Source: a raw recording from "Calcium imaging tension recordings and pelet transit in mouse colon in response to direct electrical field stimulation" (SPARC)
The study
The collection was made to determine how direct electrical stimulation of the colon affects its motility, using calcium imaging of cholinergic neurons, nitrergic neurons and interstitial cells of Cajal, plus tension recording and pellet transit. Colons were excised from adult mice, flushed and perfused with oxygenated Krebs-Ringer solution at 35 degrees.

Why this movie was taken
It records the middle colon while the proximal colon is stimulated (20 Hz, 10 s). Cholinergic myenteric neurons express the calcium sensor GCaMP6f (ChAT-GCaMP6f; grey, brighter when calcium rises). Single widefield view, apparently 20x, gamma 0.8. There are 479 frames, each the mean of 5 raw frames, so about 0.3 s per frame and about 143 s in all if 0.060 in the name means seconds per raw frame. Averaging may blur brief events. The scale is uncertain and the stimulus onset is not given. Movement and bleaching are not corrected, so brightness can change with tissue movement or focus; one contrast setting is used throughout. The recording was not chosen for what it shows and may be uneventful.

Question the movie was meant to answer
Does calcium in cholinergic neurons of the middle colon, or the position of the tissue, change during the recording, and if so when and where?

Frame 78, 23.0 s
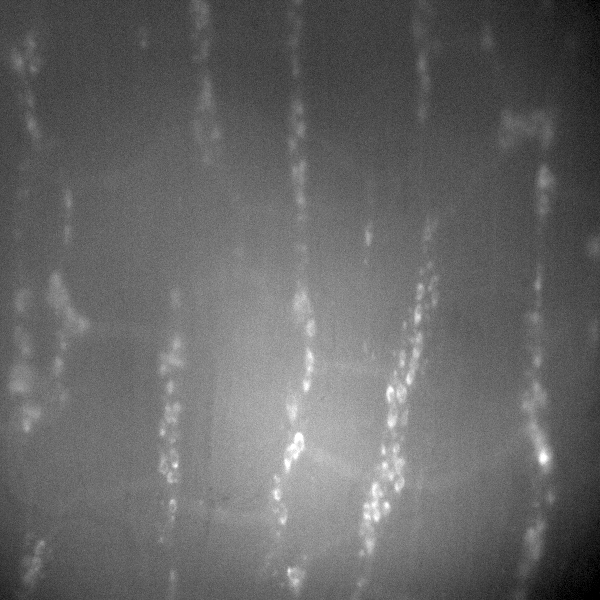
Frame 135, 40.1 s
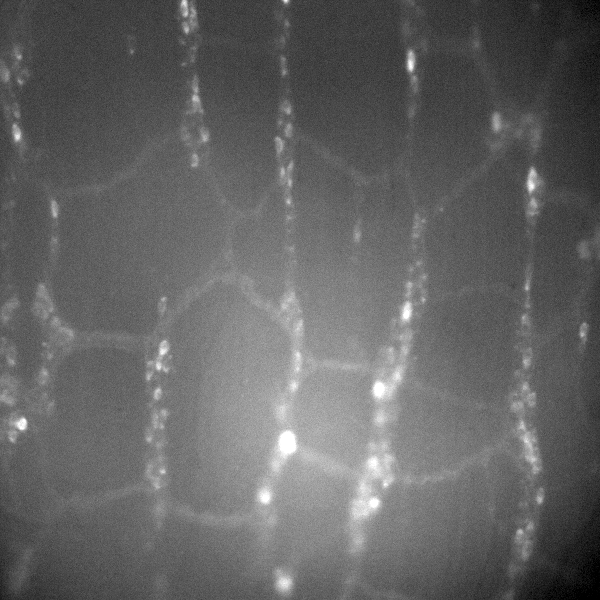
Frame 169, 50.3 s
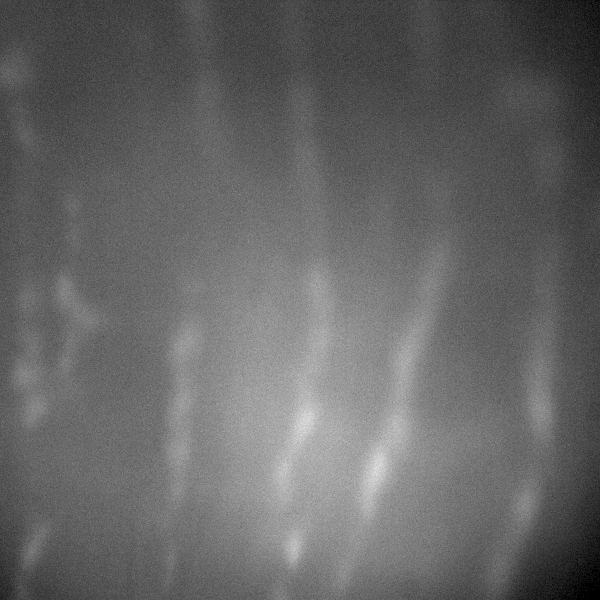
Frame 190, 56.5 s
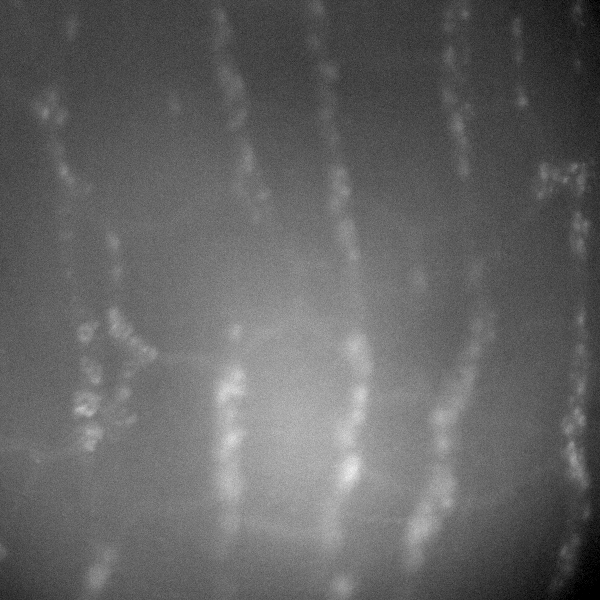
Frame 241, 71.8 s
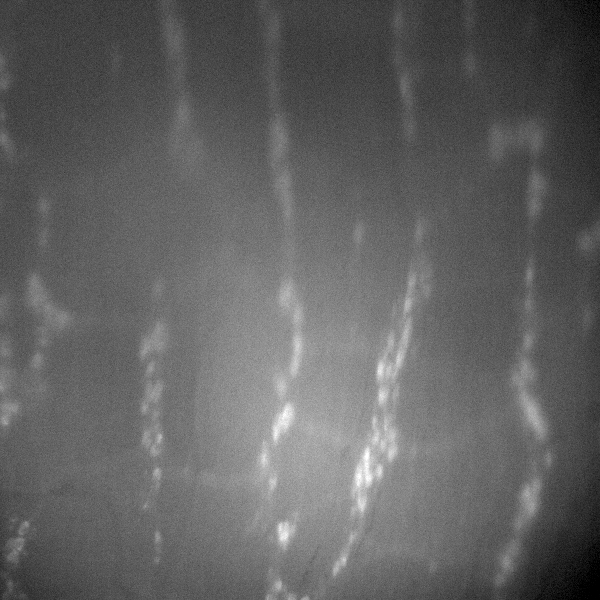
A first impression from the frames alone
The large contraction starts about when a 10 s train beginning at recruitment would end: a candidate off-response. Seen: recruitment starts near 37 s, the last clearly active cells fade near 48.5 s, and the big movement begins near 49.5 s. If the 10 s train began with recruitment (inference), it ended near 47 s, so the wall contracted about 2 to 3 s after stimulation and not during it. Known: enteric inhibitory transmission can be followed by rebound contraction on release. An off-contraction would explain why cholinergic activity accompanies a quiet wall. Delayed excitatory drive or a contraction propagating from the proximal colon explains the same order.

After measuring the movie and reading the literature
Colon contracts just after distant stimulation stops
In six recordings of mouse colon, the first large, fast movement of the middle colon came roughly 2 to 4 seconds after a 10-second stimulation of the upper colon should have ended, a timing the laboratory's own paper already reports; whether the stimulation's end causes it is untested.

Does the middle colon contract because a 10 s proximal train ends? That needs trains of different length, sham trials and blockers of inhibitory transmission. None exists among the listed movies, so the cause is untested.

The order of events is real. In the main movie 26 of 38 bright regions, with the connecting tracts, brighten within the train window. The wall moves at about half its earlier rate, then displacement jumps from under 1 px to over 14 px per frame at frames 166-168 and the sheet bends out of focus. Frame averaging blurs this by a quarter second at most.

The reader's clock was probably 20% slow. The matching paper used 20 frames/s, 2-minute videos and stimulation at 30 s, placing the train at frames 121-161. The contraction then begins 1.75 s after the train and 11.75 s after its start. This remains inferred; in the nNOS movie 8 of 38 regions brightened slightly before frame 121.

In 6 of 6 movies the large fast movement starts after frame 161, with lags of 1.75-4.25 s. It is not equally clean. One ChAT movie also moved early in the train, and its large phase came near frame 187. The Kit movie passes the strictest threshold for one frame only. Quieting during the train is seen in 4 of 6 movies, and in two ChAT movies it is weak or reversed.

Is inhibition holding the wall? In the one nNOS movie, 34 of 38 regions stayed active to the end of the train, and 24 of those 34 dimmed before the wall moved. In the one Kit movie the pacemaker rhythm continued while the wall was still. Both fit inhibition of the muscle, but neither tests it. Cholinergic cells do not uniformly switch off first: 16 of 17 and 13 of 16 fell in two movies, but 3 of 17 and 3 of 7 in others.

The paper (PMC11937701) already reports contraction just after proximal stimulation in 11 of 16 cases, and during it in 4 of 16. Mean onsets from stimulus start were 10.4 s for a 10 s train, and 11.5 and 10.9 s for 5 s brushing or stretching. Delay did not follow stimulus length, which disfavours a strict off-response, although the stimuli differ in kind. Its authors propose relaxation lasting the stimulus, then a delayed propagating contraction.

I favour that reading (about 55%) over an ungated delayed contraction (24%) and strict rebound (17%). The timing is sound but already published.

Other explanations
1. Strict rebound (off) contraction caused by the train's end, about 17%. For: 6 of 6 lags after the inferred end. Against: the paper had movement starting during the train in 4 of 16 and just after in 11 of 16; mean onset from stimulus START was 10.4 s for 10 s EFS, 11.5 s for 5 s brushing and 10.9 s for 5 s stretching, so delay did not track stimulus length. Stimulus kind differs, so this is suggestive only.

2. Delayed propagating contraction with no gating by inhibition, about 24%. For: similar delays across stimuli; no clear quieting in 2 of 6 movies. Against: quieting in the other 4 of 6.

3. Coincident spontaneous contraction, about 2%. Against: 6 of 6 aligned (shift test p = 0.0002); spontaneous complexes about every 200-250 s in the paper.

4. Splice, refocus or stage artefact, about 2%. Against: bending and displacement over many frames, differing between preparations.

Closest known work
PMC11937701 (opened): same preparation, stimulus, cell types and timing result. It explains the contraction as delayed and propagating after stimulus-long relaxation, not as rebound. Left as new after it: nothing in the timing; only the untested rebound reading and the one-movie observation that ICC rhythm continues while the wall stops, which I did not see in the passages read.

PMC6416298 (opened only for rebound/post-stimulus terms, no match): abstract reports nitrergic tonic inhibition of mouse proximal colon through ICC; no timing after a train.

PMC8355373 (abstract only): inhibitory and excitatory inputs in distal colon before the propagating contraction arrives; propulsion, not EFS.

PMC4021129 (abstract only): CMMC frequency and velocity; no proximal-EFS timing seen.

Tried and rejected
- 0.060 s per raw frame: replaced by 0.05 s, since the paper's 20 frames/s and 2-minute videos fit. The clock remains inferred.
- My earlier wording 'movement only after the train in all movies': withdrawn; other3 moved at frames 126-135.
- My earlier wording that the wall is still during the train: narrowed to a lower movement rate in 4 of 6, with slow drift in several.
- 'Neurons switch off before the contraction': not general. Falls over 30% before movement in regions still active at 157-161: main 3/7, other2 3/17, other3 13/16, other4 16/17, nNOS 24/34.
- Whole-field mean as calcium: peaks during defocus.
- Phase correlation to frame 1: fails after frame 177.
- Left ICC silent in the train (from stills): wrong; the kymograph shows both sets pulsing.
- 'Steepest fall' column of a check: mis-indexed, not used.
- Searches for colon rebound contractions: no closer open case found.

